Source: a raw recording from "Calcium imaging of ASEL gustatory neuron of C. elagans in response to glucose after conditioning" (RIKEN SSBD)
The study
Adult worms carrying the FRET calcium indicator YC2.60 in the taste neuron ASEL were kept overnight on NaCl-free plates with 100 mM glucose (conditioned) or none (naive), then imaged in a microfluidic device while glucose at the nose was stepped. Groups are naive wild type (control), conditioned wild type and conditioned unc-13(e51), a mutant defective in synaptic transmission.

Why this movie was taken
It is one recording of several, made to compare ASEL calcium between these groups. This worm is conditioned wild type (archive strain JN2103). Three panels show the same field of the head: CFP (left), YFP (middle; shared grey scale, gamma 0.65) and YFP/CFP ratio (right; blue 1.4 or less, lower calcium, to red 2.8 or more, higher calcium; brightness follows total fluorescence). 241 frames, about 0.55 s apart, about 132 s; 0.4 µm per pixel (archive value). Glucose is 15 mM, 0 mM from about frame 101 (55 s), and 15 mM again from about frame 201 (110 s); switch frames are inferred. Channels were aligned, background-subtracted and smoothed, without motion, bleaching or bleed-through correction. Movement and focus alter brightness; colour at dim edges or in autofluorescent tissue is not a calcium readout.

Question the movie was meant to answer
Does the ASEL YFP/CFP ratio change during the recording, and if so when, in which direction and how does this relate to the glucose switches?

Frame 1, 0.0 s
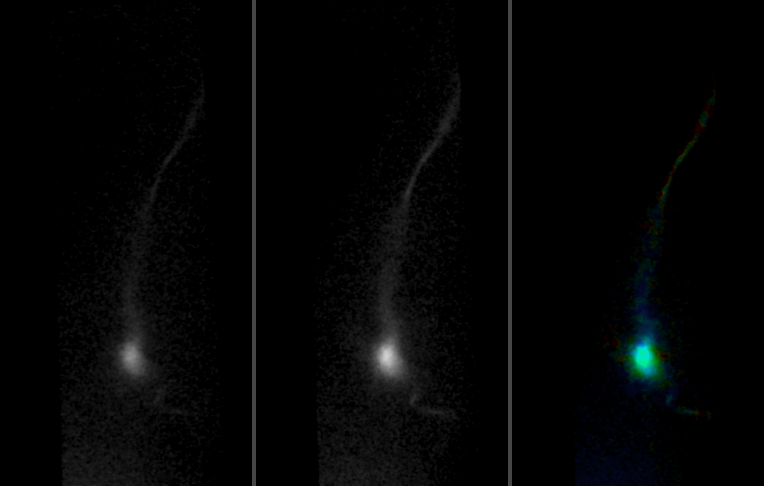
ASEL is a bipolar taste neuron of the left amphid. Its dendrite runs forward to the nose, where a ciliated tip is exposed to the outside, and its axon joins the nerve ring to drive interneurons that steer the worm. In other work, ASEL is activated by rises in NaCl: cGMP signalling opens TAX-2/TAX-4 cation channels in the cilium, and the voltage-gated channel EGL-19 is needed for calcium to rise in the cell body (PMC6401061). How glucose acts on it is less clear. Here YC2.60 reports that calcium: when calmodulin in the sensor binds calcium, CFP passes more energy to YFP and YFP/CFP rises. The experiment asks whether removing and restoring glucose changes ASEL calcium after a night of salt-free, glucose-rich conditioning; the unc-13 group tests whether any response depends on synaptic transmission.

The neuron is now in 15 mM glucose. Its cell body carries most of the sensor and sits at a lower ratio, about 1.85, without the high values expected of strong activation. One frame cannot show whether this is a settled baseline. The dendrite extends toward the nose, and a thin bent process leaving the opposite side of the cell body is probably the axon. Both are too dim for their ratio to be trusted, so the cell body is the place to read calcium.

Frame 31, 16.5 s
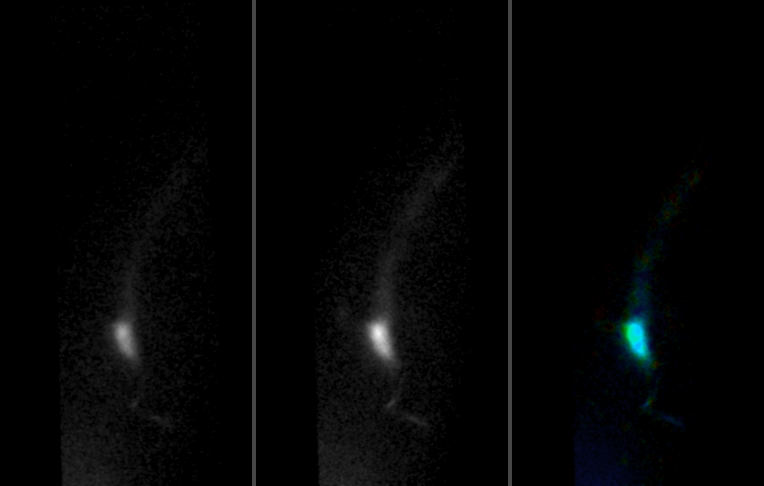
ASEL probably fired a calcium transient with no change in glucose, starting almost 50 s before the first switch. The cell-body ratio sank from about 1.85 to 1.55 by 5.0 s, began to climb at 5.5 s, and reached about 2.4 at 8.8 s. It then fell more slowly, through about 2.2 at 11.0 s and 1.95 at 13.8 s, to about 1.8 now.

Focus alone is unlikely to explain this: during the rise the cell body keeps nearly the same place and blur, and CFP loses about a third of its brightness while YFP holds steady, as expected if the sensor transfers more energy. The dendrite seemed to rise too, but it is too dim to trust.

Fast entry through voltage-gated channels followed by slower pumping, and slow calcium release from this high-affinity sensor, would fit this shape. The head was swinging widely until about 5 s and then held almost still through the rise, so the trigger could be linked to the motor state as well as intrinsic or synaptic; this movie cannot tell. The baseline is therefore not flat, so a glucose response must stand out from such activity.

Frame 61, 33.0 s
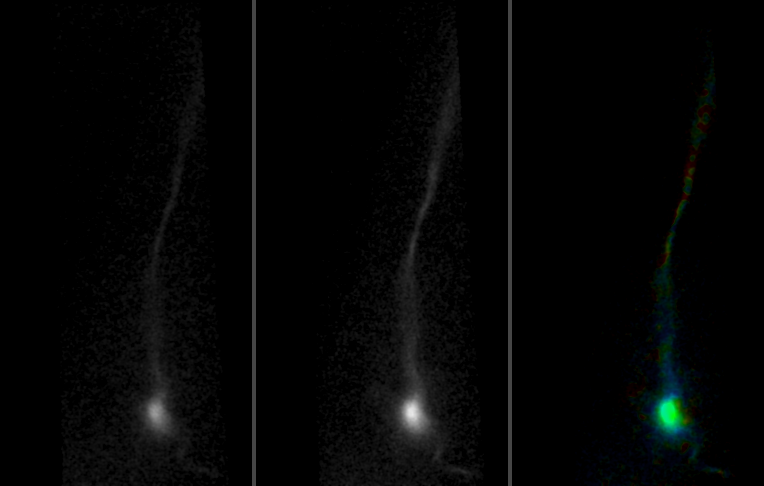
ASEL fires a second calcium transient, still in 15 mM glucose; it starts about 29 s and peaks about 26 s before the switch. The cell-body ratio first sinks further, to about 1.6 by 24-25 s, as calcium keeps clearing after the first event. It then jumps from about 1.6 at 25.9 s to about 2.1 at 27.0 s, peaks near 2.3 from 28.6 to 29.7 s, and is down to about 1.95 now.

The cell body is similarly blurred at 24.8 and 27.5 s, yet the ratio differs sharply. CFP dims through the rise while YFP holds steady, as expected if the sensor transfers more energy. Dendrite and axon appear to rise too, consistent with a cell-wide event, though both remain too dim to trust.

The repeat after roughly 20 s strengthens the case for recurrent spontaneous activity, probably brief depolarizations opening voltage-gated channels. The head swings widely from 16.5 to 25 s while the ratio only drifts down, then holds still as the ratio rises. Swinging itself therefore does not create the rise; as with the first event, the onset coincides with a pause in head movement.

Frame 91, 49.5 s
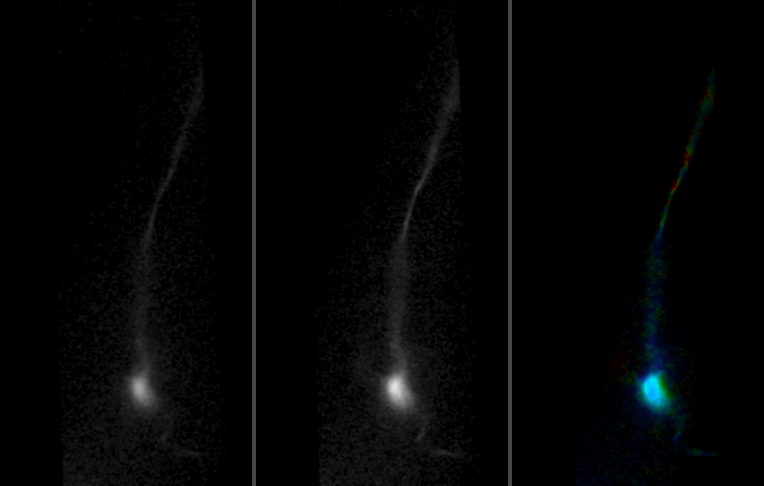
ASEL fires a third calcium transient, again in constant 15 mM glucose and about 15 s before the switch. Calcium from the second event first clears, taking the cell-body ratio to about 1.7 by 37-39 s. The ratio then climbs from 39.6 s to about 2.2 at 41.2 s and 2.3 at 42.4 s, and falls over roughly 7 s, through about 2.1 and 1.9, to about 1.7 now. Between 46.8 and 49.5 s the cell body keeps similar sharpness although the head swings, so this decline is unlikely to be a focus effect.

Rises have now started about 20 and then 13 s apart, with similar peaks, so ASEL probably depolarizes repeatedly, with pumps restoring low calcium between events. The head swings into a new bend at 39.6 s and then holds it almost motionless while the ratio rises; the first two rises also came during such pauses, each in a different posture. Movement alone therefore does not raise the ratio, and no single bend is required, but a link to pausing through motor feedback, or to a shared command, remains possible. Calcium is again low before glucose removal, so a single rise afterwards could simply be the next event.

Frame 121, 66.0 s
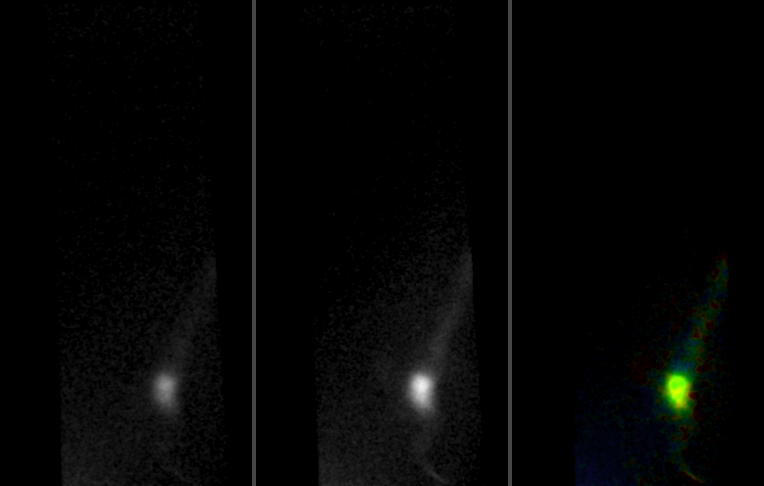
ASEL calcium jumps again just before the inferred glucose removal, and this time it stays raised. The cell-body ratio is still about 1.7 at 52.3 s, begins to climb at 52.8 s and is already about 2.3 at 54.5 s. The head holds nearly the same bend across this jump, and CFP dims while YFP rises slightly, so calcium entry explains it better than movement or focus.

The onset therefore cannot be credited to glucose unless the switch came early. It comes about 13 s after the previous onset, matching the last interval, and like the earlier rises it begins during a pause of the head. In recordings of two other conditioned worms, the jump starts about 2 s later, at 55-55.5 s, the expected time of glucose removal. What follows here differs from earlier events: calcium reaches about 2.4 at 55.6 s, has a second peak of about 2.4 at 58-59 s, sinks only to about 2.0 by 63.8 s, then climbs to about 2.3 now. After the third event it had neared 1.7 within about 7 s.

Glucose loss probably maintains depolarization or adds further events before pumps finish clearing calcium. Whether ASEL senses this itself or receives synaptic drive cannot be read from this worm.

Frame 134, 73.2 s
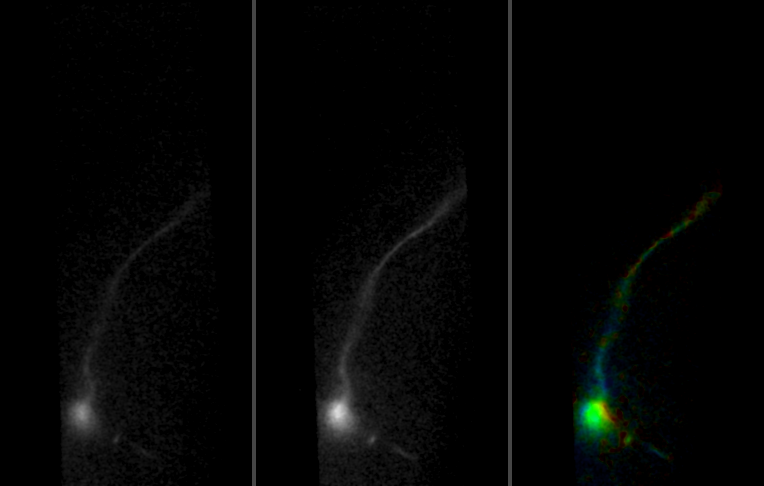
ASEL calcium now falls back from its latest post-switch peak, but it does not return to the lows seen before glucose was removed. The cell-body ratio is about 2.3 at 66.6 s and 2.2 at 67-69 s, drops to about 2.1 by 69.3 s, stays near 2.0 from 70.4 to 72.6 s, and edges back to 2.1 at 73.2 s. The large head movement between 66.0 and 67.1 s leaves the ratio almost unchanged, and sharpness changes little as the ratio drifts down despite further swings, so calcium clearance explains the drop better than movement. Increased blur could contribute.

The early fall resembles that after the third event, but it stops at a higher level. Pumps are probably clearing calcium against some continuing entry, leaving ASEL moderately raised about 18 s after the switch. This supports a prolonged change beginning around glucose loss, though closely spaced spontaneous events could also produce it. The cross-cell ratio gradient at 72.0–73.2 s is probably slight channel misalignment, not local calcium entry on the axon side.

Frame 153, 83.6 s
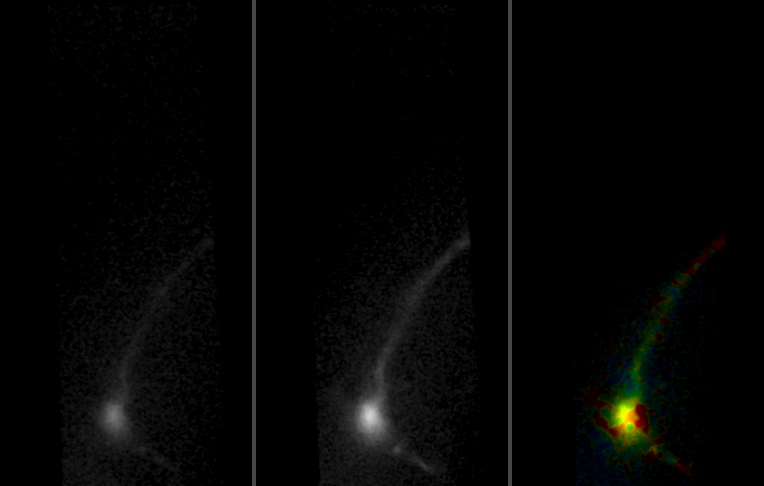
ASEL fires again in glucose-free medium, reaching its highest calcium so far. From the trough near 2.0, the cell-body ratio climbs through about 2.3 at 74.8 s to about 2.6 at 76.5 s, then stays between about 2.5 and 2.7 for some 7 s, and is about 2.5 now, far above the pre-switch lows. The flattening seen near 72 s was therefore a trough between events rather than a settled level, and this event is a plateau rather than a brief transient.

The head barely moves during the rise and plateau, and CFP falls more than YFP, favouring stronger calcium entry over movement. Sharper focus on the dendrite and a dimmer cell body make the exact peak less certain, and the high values along the cell's dim edges are not calcium readings.

This peak comes about 11–12 s after the previous one. Lasting depolarization after glucose loss could bring calcium channels closer to threshold and hold some of them open, so that entry keeps pace with pumping for several seconds. The long pause of the head is an alternative correlate, since earlier rises also came during pauses. The cause, intrinsic or synaptic, remains open.

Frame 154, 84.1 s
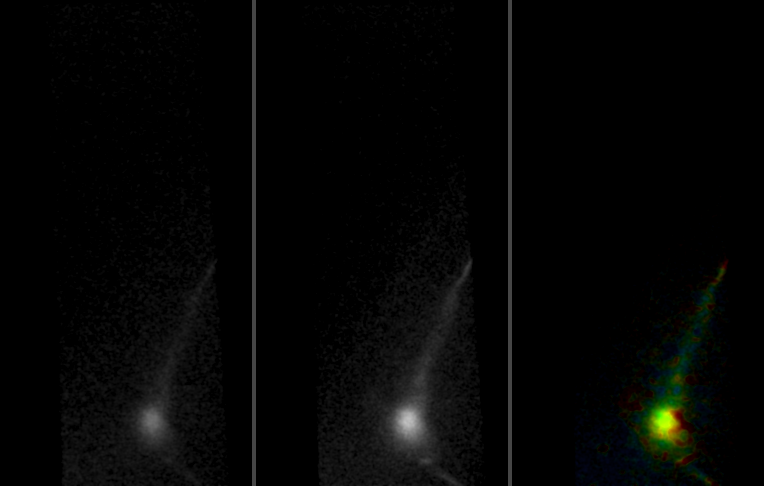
ASEL calcium stays raised, falling only slightly, while the head makes a quick swing in glucose-free medium. The cell-body core goes from a ratio of about 2.5 to about 2.3 in half a second. That fits the first clearing after the plateau of 76.5–82.5 s, with pumps and exchangers probably gaining on calcium entry, but so small a step could also come from the movement and a change in focus.

The swing, presumably driven by head muscle, shifts the cell body by more than its own width and straightens the dendrite, yet the core ratio stays high. This again argues that displacement alone does not create the large rises, although a calcium response to the movement could take longer to appear than half a second. The high values along one flank of the cell body lie in its dim margin, probably reflect imperfect channel overlap, and are not local calcium entry.

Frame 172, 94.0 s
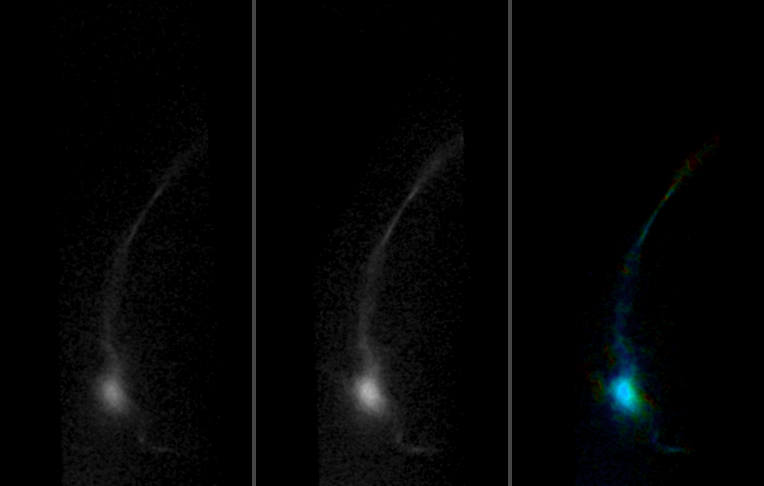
ASEL clears its calcium and returns to pre-switch levels while glucose is still absent. The cell-body ratio falls steadily from about 2.3 to 1.95 at 87.5 s and 1.75 at 90.8 s, then flattens near 1.7 through 94.0 s. The head and focus change little from 87.5 to 92.4 s, so the fall reflects the sensor releasing calcium better than movement does. The new bend at 94.0 s brings no rise, and neither does the quiet stretch before it, so holding still does not by itself raise calcium.

The raised state thus lasted roughly 30–35 s after glucose removal, and no new event has appeared for about 11 s since the plateau ended. The fall takes about as long as after the third event, suggesting that calcium entry has largely stopped and pumps and exchangers are working unopposed. A glucose-off response that adapts, or fading synaptic drive, would fit; so would a chance cluster of spontaneous events. Absence of glucose alone does not keep calcium high in this worm.

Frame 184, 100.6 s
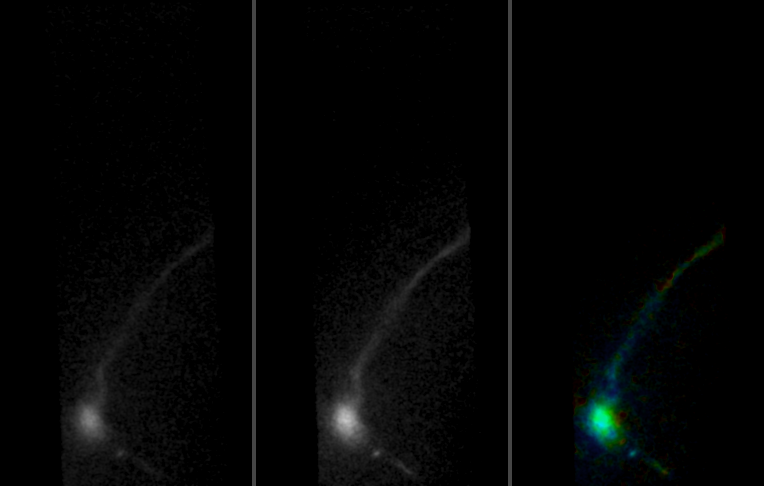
ASEL calcium edges up again from about 41 s after glucose removal and about 14 s before glucose is due back. The cell-body ratio stays low, near 1.7, through 95.2 s, then climbs through about 1.85 at 97 s to 1.9 at 98 s, and stays near 1.9 to now. This is slower and much smaller than the pre-switch events, which reached about 2.3 within 3 s, so weaker or less synchronized calcium entry is probable.

The head shifts and bends as the rise begins and the cell body is strongly blurred, so movement or focus could contribute. The ratio stays raised from 98 to 100.6 s with the head nearly still, which favours a small real entry, but the change is only about 0.2.

With no known glucose change, this probably marks weak spontaneous activity, about 22 s after the start of the last large rise, rather than continuation of the response to glucose loss. The head has paused in nearly the posture it held during the high plateau, yet calcium stays far lower, so neither this position nor this pause explains a large rise. Calcium is slightly raised as the next switch approaches.

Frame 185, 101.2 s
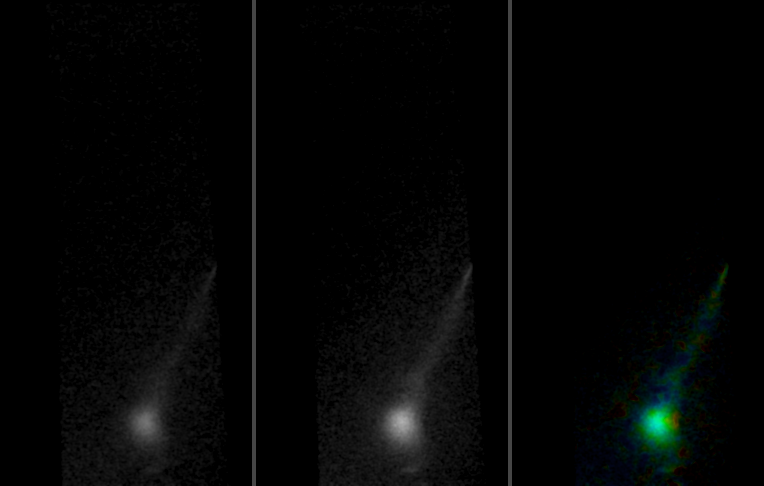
ASEL calcium stays slightly raised, with no detectable change over this half second in glucose-free medium. The cell-body core keeps a ratio near 1.9 while the head swings sideways by more than a cell-body width and the dendrite goes from curved to nearly straight. The neuron is therefore neither starting a sharp new transient nor clearing calcium quickly. Weak entry, probably through voltage-gated channels, may be roughly balancing pumps, but half a second is too short to establish a plateau.

The swing, presumably driven by head muscle, also takes the cell body and axon slightly out of focus. The steady core ratio through this supports the view that displacement alone does not create the large rises, though a delayed neural response to movement remains possible. The higher values along one flank lie in the cell's dim margin and are not local calcium entry. Glucose is expected back in about 9 s.

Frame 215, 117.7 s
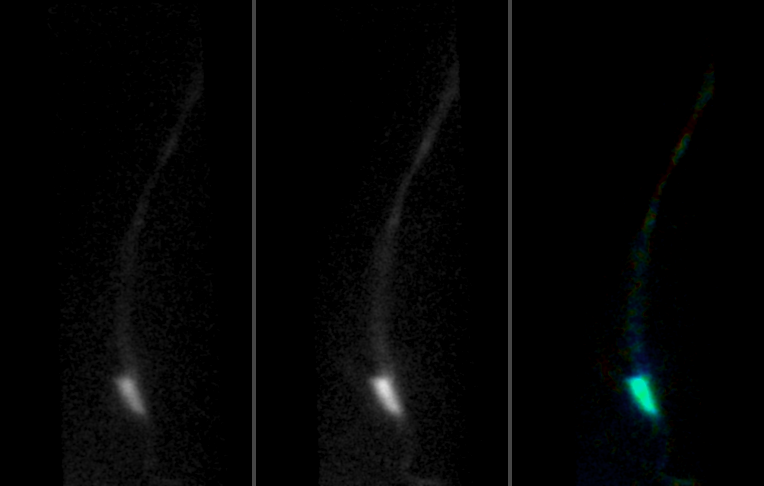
ASEL fires its largest calcium transient just before the expected return of glucose, then clears most of it within about 8 s. The weak rise first subsides, taking the cell-body ratio from 1.9 to about 1.7 by 104.5 s, so calcium is low just before the switch. The ratio starts up at 108.4 s, reaches about 2.5 at 109.5 s and peaks near 2.8 at 110.0–110.6 s, then falls through about 2.55 at 112.2 s and 2.1 at 114.4 s to about 1.9 now. CFP dims by about a quarter as YFP brightens by about as much, the clearest sign of sensor energy transfer, so calcium entry is real although the head drifts slowly during the onset.

The rise begins about 1.5 s before the inferred switch, so glucose can be credited only if it arrived early. In recordings of two other conditioned worms the ratio falls after glucose return, so this upward jump is not the usual response to it. A spontaneous event like those before the first switch is the likelier reading; a flow or pressure effect is possible. Unlike after removal, calcium does not stay raised here, suggesting that entry soon stopped and pumps took over.

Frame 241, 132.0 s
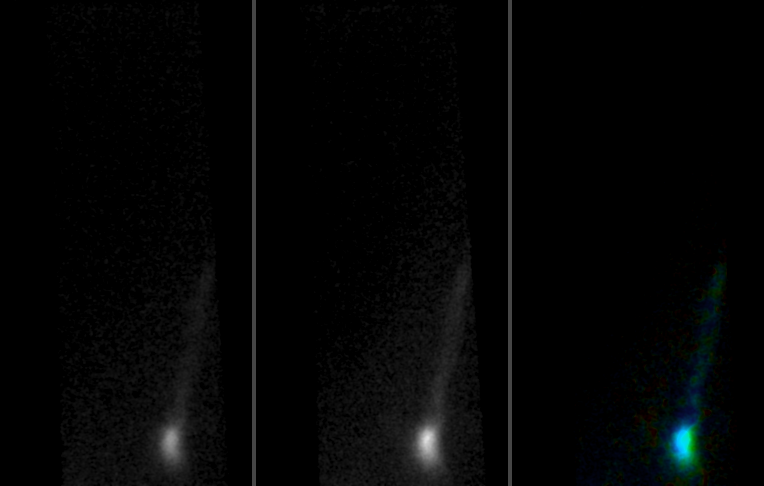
ASEL finishes clearing the calcium from the transient around glucose return and settles at its low baseline, with 15 mM glucose present. The cell-body ratio falls from about 1.9 through 1.75 to about 1.65 by 123–125 s, slowing as it nears the floor even though the head swings repeatedly. This fits pumps and exchangers working with little new entry, and shows that restored glucose does not hold ASEL active.

At 128–129 s a strong bend carries most of the cell body out of view, so the sudden step to about 1.9 there is not a calcium reading. Once the cell is back, blurred, its core reads about 1.8 at 129.8 s and now. A weak transient is possible, but blur and the uneven flank make movement at least as likely.

Over the whole recording, ASEL fires repeatedly without glucose changes, and the rises near both switches begin before the inferred times. Only the first is followed by a prolonged elevation, of about 30–35 s. In other recordings, two conditioned wild types and two unc-13 worms show raised calcium after glucose removal and a fall after its return, so a glucose-off response that can survive loss of synaptic release probably contributes here. One naive worm shows only a small step, but so few animals cannot establish an effect of conditioning.

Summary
ASEL senses chemicals through a ciliated dendrite at the nose and signals through an axon in the nerve ring. Depolarization probably admits calcium through voltage-gated channels, and pumps and exchangers then clear it; YC2.60 reports the balance as YFP/CFP. In constant 15 mM glucose, the cell body made three transients, starting near 5.5, 26 and 39.6 s, each rising within about 3–4 s to 2.3–2.4 and falling toward 1.6–1.7. A fourth rise began at about 52.8 s, about 2 s before the inferred glucose removal, and was at 2.3–2.4 by 55 s. Calcium then stayed raised, with further peaks near 58–59 s (2.4) and 66 s (2.3) and a plateau at 76.5–83 s (2.5–2.7), before returning to about 1.7 by 91–94 s, still without glucose. A weak rise to about 1.9 at 98–102 s subsided. The largest transient began at 108.4 s, about 1.5 s before the expected glucose return, peaked near 2.8 at 110–110.6 s and cleared to about 1.65 by 123–125 s. The last readings, near 1.8, are confounded by head swings.

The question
The ratio clearly changes, but this worm alone answers only partly how that relates to glucose. The rise at 52.8 s precedes the inferred switch and fits the preceding 13 s interval, so its onset is probably spontaneous. The elevation of about 30–35 s that follows is unlike the brief earlier events, and a response to glucose removal probably sustains it. Other recordings support this: two conditioned wild types and one unc-13 worm jump up at 55–56 s, a second unc-13 worm rises more slowly, and all four fall after glucose returns. The removal response can therefore occur without normal synaptic release. The jump near glucose return in this worm starts too early and goes the opposite way from those recordings, so it is probably spontaneous. A naive worm showed a small step at removal and spontaneous transients too; these few animals cannot establish an effect of conditioning.

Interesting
1. ASEL shows recurrent transients without a glucose change, starting about 20, 13 and 13 s apart. The large rises begin as the head pauses, in different postures, although some pauses bring no rise. They could reflect intrinsic excitability, network input or motor feedback. I am fairly confident they are real calcium events, but not of their cause; the link to pauses is suggestive only. Longer recordings in constant glucose, in wild type, unc-13 and immobilized worms, would help.

2. Rises lead both inferred switches by about 1.5–2 s although glucose changes in opposite directions. The switches might coincide with spontaneous events, or the times might be slightly off in this recording; a flow or pressure response is less likely, because the other recordings did not rise at both. Confidence is moderate for spontaneous onset. A dye marking fluid arrival, glucose-to-glucose switches and randomized switch times would test this.

3. After removal, peaks ride on raised calcium and end in a 7 s plateau, then calcium returns to baseline with glucose still absent, whereas the two other conditioned wild types stayed largely raised until glucose returned. This could mean adaptation, calcium-dependent inhibition or fading drive. Confidence is high for the pattern, low for the mechanism. Repeated and longer glucose-free steps, voltage imaging, and unc-13 or calcium-channel mutants could distinguish these.

